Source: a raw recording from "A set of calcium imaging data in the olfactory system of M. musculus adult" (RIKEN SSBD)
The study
Two-photon GCaMP imaging in living adult mice of olfactory sensory neurons and of mitral/tufted cell dendrites in olfactory bulb glomeruli, under controlled nasal airflow. Series vary airflow rate, odor, dilution, and periodic versus continuous airflow.

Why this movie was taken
It is one trial of a concentration series in a tracheotomized mouse. The caption gives ethyl hexanoate 1:300 (inferred from the label 'Ehx300'); the file name covers both amyl acetate and ethyl hexanoate, and a sister trial used amyl acetate 1:300. The cells are inferred to be mitral/tufted cells expressing GCaMP3 (brighter when calcium rises). Artificial sniffing, about one cycle per 0.6 s (inferred). Both panels show the same 509 x 24 µm strip (0.66 µm per pixel). Top: fluorescence in gray. Bottom: dF/F against the mean of 48-53 s; black no change, red +30%, yellow +80%, white +150% or more, blue -25%, cyan -50%. 207 frames, 0.106 s apart, each the mean of 3 scans, cover 48.0-69.8 s of a 73 s recording. Odor onset at about 55 s is inferred from other trials, unconfirmed here. No motion or bleaching correction, so shifts in position or focus can also change the dF/F colors; strong signals can clip.

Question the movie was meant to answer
Does fluorescence in this strip change around the presumed odor period, and if so where, when, and with any relation to the sniff cycle?

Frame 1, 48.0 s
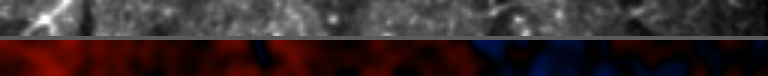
The strip crosses the glomerular layer of the olfactory bulb, where the tufted apical dendrites of mitral and tufted cells receive glutamate from sensory axons. In mice, each glomerulus normally collects axons from neurons expressing one odorant receptor, so an odor recruits a particular set of glomeruli, while periglomerular and short-axon cells restrain or suppress others. Sensory neurons also respond to airflow itself, so even clean-air sniffs can drive rhythmic input. Here the tracheotomy separates breathing from nasal flow, and the experiment asks how ethyl hexanoate adds to that imposed rhythm. GCaMP3 reports the dendritic calcium that follows synaptic drive and spiking, smoothed by its slow decay.

The dendrites now appear to be at rest, before the presumed odor. Their resting GCaMP3 fluorescence shows fine-grained neuropil, probably glomerular tufts, plus a bright branched process near one end that is likely a thick dendrite. Dark gaps may be vessels or unlabelled cells. Calcium signal is modestly above the baseline mean around that process and across the adjoining neuropil, and slightly below it in part of the other half. This could be one phase of sniff-driven or spontaneous activity, but a small tissue shift would look similar; one frame cannot separate them.

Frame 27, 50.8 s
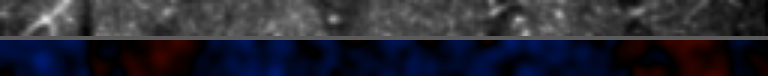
The dendrites are already following the imposed sniff while no odor response is present. Calcium around the thick process peaks about every 0.6 s, near 48.0, 48.6, 49.2, 49.8 and 50.4 s, swinging roughly 6% either side of baseline, and the neuropil elsewhere pulses more weakly at the same period. The initial elevation around the process is therefore one peak of this cycle, gone within 0.3 s and back at 48.6 s, and the slight dimming across much of the strip near 50.7 s is one of its troughs.

The period matches the artificial sniff. In tracheotomized rats, moving deodorized air through the nose is enough to impose a slow rhythm on the bulb, probably through mechanosensitive sensory neurons (PMC3027679), so airflow alone could drive these pulses. The neuropil at the far end tends to peak about 0.1 s before the thick process, which suggests that different glomeruli follow the same airflow at different phases. GCaMP3 smooths each volley, so the calcium swings understate how sharply the input is timed. An odor response must stand out against this rhythm in size, duration or glomerular specificity.

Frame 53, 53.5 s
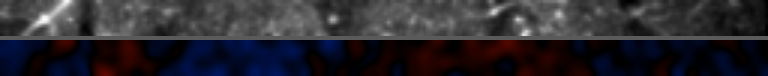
The dendrites remain in their pre-odor state, with the sniff rhythm continuing and single cycles now and then enlarged in one neuropil territory. Near 51.0 s the neuropil between the central dark gap and the curved processes rises about 10%, most strongly along the bright process at its far edge, where it reaches nearly 30%. One cycle later, at 51.5-51.6 s, the rounded neuropil on the near side of the gap rises about 12%, together with the neuropil beyond the curved processes, while the first territory stays near baseline. Both events fade within about 0.3 s. The following cycles are more even, and at 53.5 s the first territory is slightly up while the near-side one is about 5% low.

Such territory-specific pulses fit separate glomeruli, each receiving axons with its own sensitivity to airflow and sharing excitation among its own tufts. In the sister amyl acetate trial, strong odor responses end sharply at the edge of the gap and at the curved processes, which supports reading these landmarks as glomerular borders. An enlarged pulse could come from spontaneous firing added to one airflow-driven volley, or from a chance change in local inhibition. Because neighbours do not rise together, a uniform shift in tissue depth is a poor explanation.

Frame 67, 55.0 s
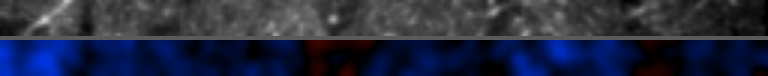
The dendrites lose a beat of the sniff rhythm and part of the field is being suppressed, at the time odor is presumed to arrive. The rhythm runs normally until 54.6 s, with troughs near 53.7 and 54.3 s and peaks near 54.0 and 54.6 s. From 54.8 s the near end then falls past its usual trough of about 9% below baseline, to 15% below at 55.0 s. The neuropil just past the thick process falls by about 8% and the territory beyond the curved processes by about 10%. Only a small central patch beside the dark gap is slightly raised.

The drop includes the diffuse neuropil as well as the thick process, so loss of calcium is a better reading than the process slipping out of focus. Sensory drive from other glomeruli can recruit interneurons that inhibit these ones; mitral and tufted dendrites in awake mice often show excited and suppressed glomeruli side by side during odor (PMC11908152). In the sister amyl acetate trial, the same near-end territories are suppressed from the same moment while glomeruli at the other end light up strongly. That supports odor arrival at about 54.9 s, although this trial carries no stimulus trace.

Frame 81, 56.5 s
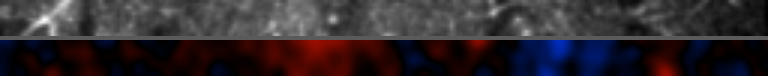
The dendrites enter a suppressed state in several glomerular territories, the main event of the presumed odor onset. The near end stays 11-18% below baseline from 55.0 to 56.3 s, and the territory beyond the curved processes 7-10% below. The sniff rhythm nearly disappears with them, shrinking to about a third of its former size at both. The thick process, its side branch and the diffuse neuropil around them dim in similar proportion and keep their pattern; defocus would spare the diffuse neuropil, so falling calcium is more likely. Odor-recruited inhibition of airflow-driven glomeruli would both lower the signal and mute the rhythm; reduced sensory input could also do so. The near end then escapes within about 0.2 s, returning to baseline at 56.5 s.

A patch around the central dark gap rises at the same onset, to about 11% above baseline by 56.3 s and up to 20% locally. The rise adds evenly to the gap and to the bright round profile inside it. That is more like glow from an active glomerulus just outside the plane than calcium in that profile. A smaller patch at the far end begins to rise by 56.5 s.

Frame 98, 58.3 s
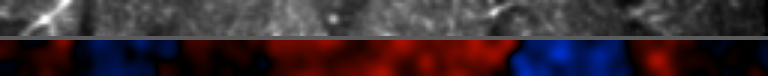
The dendrites split into territories that follow different courses. The near end has recovered its sniff rhythm, peaking at 56.5, 57.1, 57.6 and 58.2 s, up to 10% above baseline. The neuropil just past the thick process instead stays 3-8% low and pulses weakly, and the territory beyond the curved processes stays 8-10% low with almost no rhythm. Tissue movement paced by breathing should keep modulating these suppressed zones, so its absence there argues for neural pulses that inhibition or lost input can silence.

The central patch holds at about 10%, and neuropil on both sides of the gap begins to add to it on successive cycles. The territory between the gap and the curved processes reaches about 9% at 57.6 s and 13% by 58.3 s, and stops sharply at those processes. That edge matches a response border in the sister amyl acetate trial, as expected if one glomerulus is slowly recruited while its neighbour is held down. Weak ethyl hexanoate input building over several sniffs would produce this gradual rise, as would a slow escape from inhibition. The small far-end patch beside the second dark gap is also raised steadily, by about 10%.

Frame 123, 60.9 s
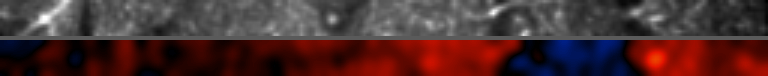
The dendrites between the dark gap and the curved processes gain calcium sniff by sniff, then the far end jumps. Successive peaks near 58.8, 59.5, 60.1 and 60.6 s climb from about 14% to 22% above baseline, while troughs also rise. Slow GCaMP3 clearance between volleys, or input that strengthens with each sniff, would build such a staircase. The territory beyond the curved processes remains 7-10% low until about 60.0 s and then eases slightly, and that just past the thick process returns to baseline. Inhibition may be easing there.

At the far end only the patch beside the second gap had been raised, by about 5-12%. Between 60.8 and 60.9 s the whole territory leaps from 6% to 17%, and its strongest spot reaches about 40%. This comes about 6 s after the onset of suppression. In the sister amyl acetate trial, suppressed glomeruli begin their release and an excited one begins to decline at this same time, so odor probably switches off here. A response to odor ending is therefore at least as likely as late recruitment. The thick process has not yet followed, so the far end leads.

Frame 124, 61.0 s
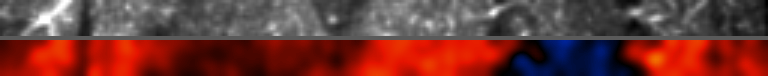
The dendrites at the near end join the burst within about 0.1 s. The thick process, its side branch and the surrounding neuropil go from 2% to 23% above baseline on average, and up to nearly 40% locally; the neuropil just past them rises from 6% to 24%. The territory between the gap and the curved processes steps from 17% to 30%, and the far end from 17% to 25%. The neuropil on the near side of the gap gains only a few percent, and the territory beyond the curved processes stays about 5% low.

So nearly synchronous a rise in separate glomeruli, including ones suppressed at odor onset, fits rebound or release from inhibition as odor leaves. In the sister amyl acetate trial, the same near-end territories go from suppressed to raised over the same moment. Transient calcium rises at odor offset are known in juxtaglomerular cells and a few glomerular regions (PMC3578271). A drop through an intermediate odor concentration that excites these glomeruli could do the same. The speed is not suspicious for the indicator, since sister-trial glomeruli rise as fast at odor onset, and the diffuse neuropil brightens along with the processes.

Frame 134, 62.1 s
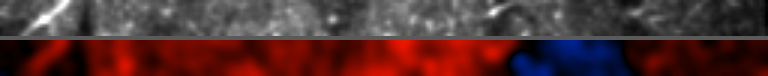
The dendrites reach their strongest calcium signal of the trial so far, then most of it subsides within a second, with each territory following its own course. The near end averages 48% above baseline at 61.2 s, nearly 70% around the thick process, and shows only a small second peak at 61.7 s. The neuropil on the near side of the gap is slower, peaking at 31% at 61.7 s. The territory between the gap and the curved processes peaks twice, near 40% at 61.2 and 61.75 s. Peaks about 0.6 s apart fit successive sniffs riding on the burst.

The far end fades from 27% to about 5% by 62.0 s and the near end to 6% by 62.1 s. Calcium clearance and GCaMP3 decay can account for this: a glomerulus in the sister trial loses half its signal in about 0.4 s as odor ends, and the near-end fall also meets a sniff trough. The side branch returns only to about its resting brightness. The central territory keeps about 20%, so its drive outlasts the burst. The territory beyond the curved processes rises to baseline at 61.3-61.6 s, then falls to about 6% below, a brief release from suppression.

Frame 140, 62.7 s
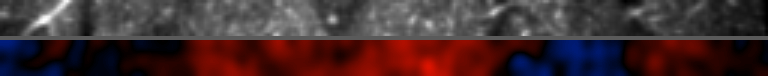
The dendrites go through another sniff-spaced pulse on top of the remaining central signal. The neuropil on the near side of the gap strengthens from 14% to 23% above baseline by 62.4 s, and the territory past the gap peaks at 26% near 62.3 s. Both weaken but remain 12-17% raised at 62.7 s. With peaks near 61.2 and 61.75 s, this third one keeps the roughly 0.6 s spacing, and slow clearance of calcium bridges the cycles.

The near end pulses to 13% at 62.3 s but drops to baseline or just below by 62.6-62.7 s, so it has no lasting elevation under its rhythm. This is the same kind of pulse it made before odor, which makes airflow-driven input the likelier cause than a new movement. The far end is nearly at baseline by 62.5 s and then rises to 6% at 62.7 s while the others are in their trough. Its early timing fits the phase lead it showed before odor rather than a separate event. The territory beyond the curved processes stays about 5% low.

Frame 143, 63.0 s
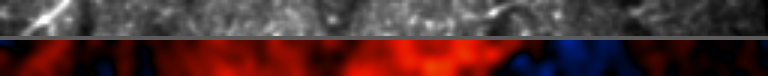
The dendrites begin another calcium pulse, now strongest in the territory between the dark gap and the curved processes. It climbs from about 17% above baseline at 62.7 s to 26% at 63.0 s, with local spots near 40%. A sniff-driven volley adding to calcium not yet cleared from the previous cycle would produce this. The neuropil on the near side of the gap peaks at 21% at 62.9 s and is already easing.

That offset of a frame or so is small, but it repeats what these two territories did before odor, when the near-side neuropil ran about 0.06 s ahead, so it probably reflects glomeruli tuned to different phases of the airflow cycle. The near end rises from just below baseline to 8%, and its process, branch and neuropil brighten together. The far end, which led this cycle at 62.7-62.8 s, is already fading to 2%. The territory beyond the curved processes stays 3-5% low. Such staggered timing is hard to obtain from one rigid movement through focus.

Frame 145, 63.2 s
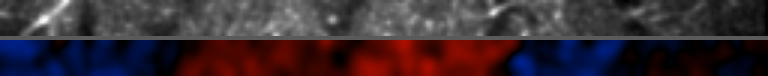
The dendrites enter the falling phase of this cycle, while the central neuropil on both sides of the dark gap keeps residual calcium. Between the gap and the curved processes the signal drops from 26% to 14% above baseline in 0.2 s, and the near-side neuropil from 16% to 9%. Calcium extrusion between volleys would lower it, and the remaining floor shows that clearance is incomplete or that drive continues.

Losing almost half the elevation in 0.2 s is quick, but a strongly driven glomerulus in the sister trial loses over a third of its signal in the same time within each sniff, so much of this trough can be calcium. At the near end, signal goes from 8% above to 7% below baseline. The diffuse neuropil there dims at least as much as the thick process and its branch, which a slip out of focus would not do, so a sniff trough is the better explanation. The far end settles at baseline, and the territory beyond the curved processes stays about 6% low.

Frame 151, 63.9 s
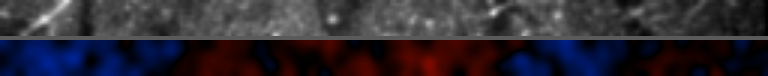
The dendrites complete one more calcium cycle, weaker than the last, as the central elevation beneath it runs down. After a trough at 63.3 s, the neuropil between the dark gap and the curved processes climbs to about 20% above baseline at 63.6 s, against 26% in the previous peak. This is the fifth peak since 61.2 s, and the average spacing is close to 0.6 s, as in sniff-driven volleys.

By 63.9 s this territory retains only about 6% and the near-side neuropil about 3%. If odor left near 61 s, as the sister trial suggests, the shrinking pulses and falling floor are the fading of an after-response: lingering odor, slow calcium clearance or circuit activity that outlasts the stimulus. Adaptation under continuing odor would look similar.

The thick process and neighbouring neuropil pulse from about 5% above baseline to 8% below, without a lasting floor. The territory beyond the curved processes reaches baseline at the same peak and falls back to about 6% low, so the sniff rhythm is beginning to return to this suppressed zone.

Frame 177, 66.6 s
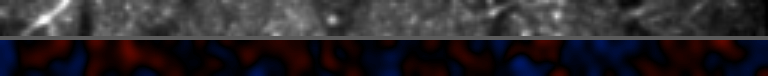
The dendrites lose the last of the central elevation and return to the plain sniff rhythm around baseline. Between the dark gap and the curved processes, peaks shrink to about 11% at 64.2 s and 6% at 65.3 s, and the troughs reach baseline from 64.4 s and about 4% below it at 65.7 s. This rundown lags by more than 3 s the time near 61 s when responses switch in the sister trial, so it is more likely a fading after-response than the moment odor stops. Clearing odor from the mucosa, calcium extrusion and adaptation could all contribute.

The near end peaks every 0.6 s, near 64.8, 65.4, 65.9 and 66.5 s, by a few percent around baseline. The far end peaks about 0.1 s earlier in these cycles, reaching 6% near 65.3 s and again at 66.4 s. The territory beyond the curved processes stays 5-8% low until 65.7 s and then rises to about baseline at 66.0 s, with a shallower dip after. Its suppression has outlasted the burst by several seconds and is now lifting.

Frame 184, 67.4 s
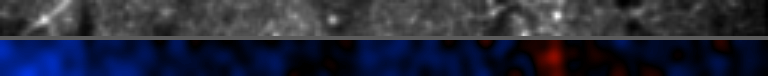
The dendrites keep their sniff rhythm without any sustained central elevation. Most neuropil dips slightly at 66.7-66.9 s, the territory on the near side of the dark gap rises about 5% at 67.0-67.2 s, and it is 4% low again at 67.4 s. Airflow alone could drive so small a volley. The near end makes only a weak upstroke, from 9% to 4% below baseline, then falls to about 13% below. Its process, branch and diffuse neuropil all dim, so lower calcium is more likely than loss of focus there, with bleaching a possible small addition to the low level.

The bright compact structure just beyond the curved processes behaves differently. It rises by 67.0 s, peaks at about 20% near 67.3 s, and is still raised at 67.4 s while much of the strip dims; the zone around it rises only 2-3%. It lies in the territory that had been suppressed, so rebound is possible. It may also be a single dendrite or small cell firing on its own. One rise in one small structure cannot decide, and a local shift into focus would look similar.

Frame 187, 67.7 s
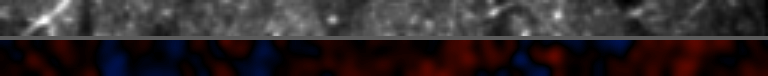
The dendrites begin another sniff-paced pulse, about 0.6 s after the last, with no return of the sustained central elevation. The far end turns upward first, at 67.5 s, and reaches about 4% above baseline by 67.6 s. The territory between the dark gap and the curved processes climbs from 5% below baseline to 4% above by 67.7 s, and the near end recovers from 13% below to about baseline.

This order repeats the pre-odor rhythm, when the far end also ran about 0.1 s ahead of the thick process, as it does in the sister trial. Glomeruli that respond to different phases of the airflow cycle would give such a fixed sequence. A tilted tissue movement could imitate it, but would not easily account for the rhythm fading where and when glomeruli were suppressed.

The bright compact structure beyond the curved processes drops from about 18% to 10% between 67.4 and 67.5 s and then holds slightly above that. The change is small and close to the frame-to-frame fluctuation, so it neither supports nor excludes a rebound from inhibition.

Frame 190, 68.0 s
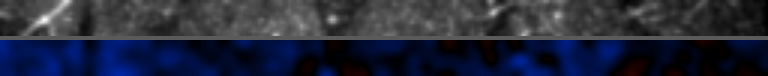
The dendrites lose the weak pulse within about 0.3 s and enter the next sniff trough, with most of the strip slightly below baseline. The near end is already falling at 67.8 s, while the territory between the dark gap and the curved processes is still about 4% raised. That territory reaches baseline at 67.9 s as the far end fades too, and at 68.0 s only small patches remain raised. With troughs near 66.8 and 67.4 s, the 0.6 s spacing persists, as airflow-driven input would without odor.

The near end averages about 9% below baseline at 68.0 s. Its thick process, side branch and diffuse neuropil all dim, which fits lower calcium better than defocus, though slow bleaching could deepen every trough. The territory beyond the curved processes falls again to about 7% below baseline, and its compact structure loses its remaining rise. Suppression there may be returning or resting drive fluctuating; the rise around 67.3 s was not the start of a lasting rebound.

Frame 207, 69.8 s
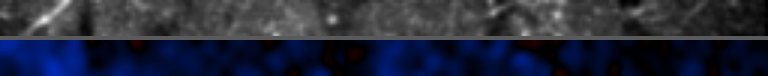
The dendrites end the movie in the same sniff-paced state in which they began it, with no return of the central elevation. The near end dips about 10-13% below baseline near 68.1, 68.6, 69.2 and 69.8 s and recovers between, a clear 0.6 s rhythm. The far end peaks slightly ahead of it, as before odor. The side branch, thick process and diffuse neuropil brighten and dim together, and the bright round profile in the central gap varies much less, so movement in depth is not needed to explain the rhythm.

The rhythm's size again varies between territories. The near end reaches 4% at 68.9 s. The territory beyond the curved processes climbs slowly from 9% below baseline at 68.2 s to 4% above at 69.5 s, a drift longer than a sniff, perhaps in resting drive or inhibition. The neuropil just past the gap sits about 5% low at 69.3 s.

The rhythm precedes and outlasts the odor period and so is not evidence of odor. The best evidence is the suppression from about 55 s, the central elevation from about 56 to 65 s, and the burst near 61 s.

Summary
Mitral and tufted cell dendrites collect sensory input in glomeruli, while local interneurons restrain them. GCaMP3 reports the resulting dendritic calcium, smoothed by its decay. From the first frame the dendrites pulse about every 0.6 s, probably with airflow, and glomerular territories keep slightly different phases. At 54.8-55.0 s the near end and the territory beyond the curved processes fall 10-18% below baseline and their rhythm shrinks. The near end recovers at 56.4 s; the far territory stays low for about 10 s. A patch around the central gap rises from 55.0 s, possibly glow from outside the plane, and the neuropil between the gap and the curved processes climbs sniff by sniff to about 20% by 60.6 s. At 60.9-61.2 s most territories burst almost together, the near end averaging nearly 50%. The burst fades by about 62 s at both ends, while central pulses on a falling floor last until about 65 s. The plain rhythm then continues to the end.

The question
Yes, although the cause cannot be proved from one trial. Fluorescence falls at the near end and beyond the curved processes from about 55 s, rises in the center from about 55-56 to 65 s, and bursts across most of the strip at 60.9-61.9 s, sparing the territory beyond the curved processes, which only returns to baseline. In the sister amyl acetate trial, responses start at about 54.9 s and switch again at 60.9-61.1 s, so odor probably lasted from about 55 to 61 s and the burst probably marks its end. The sniff-period rhythm is present before, during and after odor, so it is not itself an odor response; odor changes its size in particular glomeruli. Without an airflow trace, locking to sniff phase is inferred. Movement is an unlikely main cause: near-end process, branch and diffuse neuropil dim together at onset, the bright profile in the central gap hardly pulses, and the rhythm fades where glomeruli are suppressed.

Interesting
1. Several glomeruli, including the near end suppressed at onset, burst at 60.9-61.2 s. Rebound after inhibition, or odor concentration falling through a range that excites them, could explain it. Offset responses are known in juxtaglomerular cells and a few glomerular regions (PMC3578271). Confidence is moderate. Test: vary odor duration and see whether the burst follows offset, with a photoionization detector recording odor.

2. The territory beyond the curved processes is suppressed here, with almost no sniff rhythm from 56.3 to 60.8 s, yet is strongly excited by amyl acetate in the sister trial. Lateral inhibition recruited by glomeruli outside the strip, or reduced sensory drive, could do this. Confidence in the suppression is moderate, lower in its source. Test: block GABA receptors locally, and image sensory axons and dendrites together.

3. Before and after odor the far end peaks about 0.1 s ahead of the near end, in both trials. Glomeruli may follow airflow at fixed, individual phases. Confidence in the lag is fairly good, less in its cause. Test: log airflow, change its rate, and compare pulsed with continuous flow.

